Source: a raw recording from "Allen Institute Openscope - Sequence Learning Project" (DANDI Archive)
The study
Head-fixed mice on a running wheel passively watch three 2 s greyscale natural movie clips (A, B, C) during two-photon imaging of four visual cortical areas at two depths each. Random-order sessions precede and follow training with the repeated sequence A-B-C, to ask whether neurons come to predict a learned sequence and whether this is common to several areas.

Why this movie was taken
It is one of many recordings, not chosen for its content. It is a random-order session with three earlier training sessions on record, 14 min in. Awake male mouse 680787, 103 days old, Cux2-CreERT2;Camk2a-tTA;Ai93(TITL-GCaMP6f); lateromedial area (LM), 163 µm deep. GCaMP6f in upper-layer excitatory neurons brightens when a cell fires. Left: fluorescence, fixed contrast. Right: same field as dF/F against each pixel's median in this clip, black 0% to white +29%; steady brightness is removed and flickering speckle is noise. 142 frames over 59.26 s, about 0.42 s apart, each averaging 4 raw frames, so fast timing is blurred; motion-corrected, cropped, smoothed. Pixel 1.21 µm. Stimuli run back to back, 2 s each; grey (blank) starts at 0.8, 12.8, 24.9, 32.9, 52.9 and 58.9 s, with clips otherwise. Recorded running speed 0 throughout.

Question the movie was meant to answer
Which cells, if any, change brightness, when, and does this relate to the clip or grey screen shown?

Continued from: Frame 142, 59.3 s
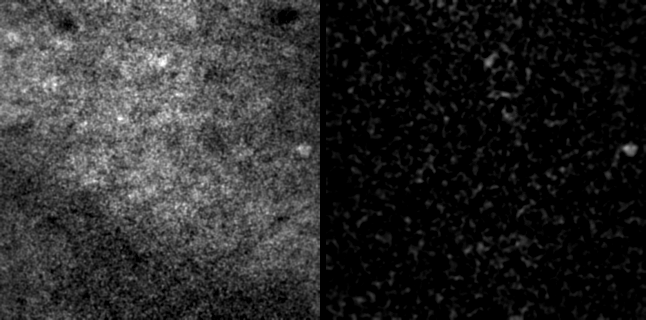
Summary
Layer 2/3 excitatory neurons in LM combine feedforward visual drive with recurrent input under inhibition; each spike burst loads the cell with calcium that mostly clears within about a second. Firing was sparse: about two in five frames had no clearly active cell, and most others had one to three. Single spikes would often be missed in imaging like this (PMC8060029).

The stimulus record shows that each clip recruited its own neurons at its own moments. Clip A drove a sequence: a mid-field neuron about 0.4 s in, a far-side cell at 0.7 s, the border neuron and its small neighbour at 0.9 s, and an edge-cut cell at 1.1 s. A neuron with a short process fired at the end of B, and upper mid-field and far-edge neurons at the end of C. In grey, once clip-end calcium had cleared, about nine frames in ten had no active soma, against three or four in ten during clips.

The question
Answered for the clearest cells. The mid-field neuron fired in all nine A clips sampled at that moment and the border neuron in all ten, neither at that phase of any other stimulus. The process-bearing neuron fired late in all nine B clips and no others. The two late-C neurons fired in all six C clips, whether A, B or grey followed, though the far-edge one also fired in B (39.5, 41.2 s). Among 130 automatically picked sources, 12 had clip responses repeating between halves of the trials beyond shuffled labels (p < 0.01; about one expected by chance). In a training session three days earlier, the mid-field cell's position lit in ten of ten A clips and the upper mid-field cell's in ten of ten C clips. Neuropil fell by roughly 5% in most grey periods. One edge cell lit only in grey (13.9, 53.4 s), too few events to call it grey-specific. This minute cannot test prediction or learning: a late-B cell could signal B's ending or the trained successor.

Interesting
First, the A neurons kept their order whatever preceded them (B, C, grey or A), so they probably track moments in the clip. High confidence; scrambling the frames within A should abolish the order.

Second, timing was fixed while strength varied: the border neuron was weak at 17.6 and 23.5 s and saturated in most other A clips. In V1, movie responses are likewise precise in time and variable in gain, there across weeks (PMC8397750). Tissue texture stayed steady, so focus change is unlikely. Relate amplitude to pupil size.

Third, the field brightened about 0.4 to 0.8 s into all six C clips, but part of the rise was similar in dim and bright tissue. It may mix neuropil activity with scattered or stray screen light. Low confidence; repeat with the screen shielded from the objective, or with a calcium-insensitive marker.

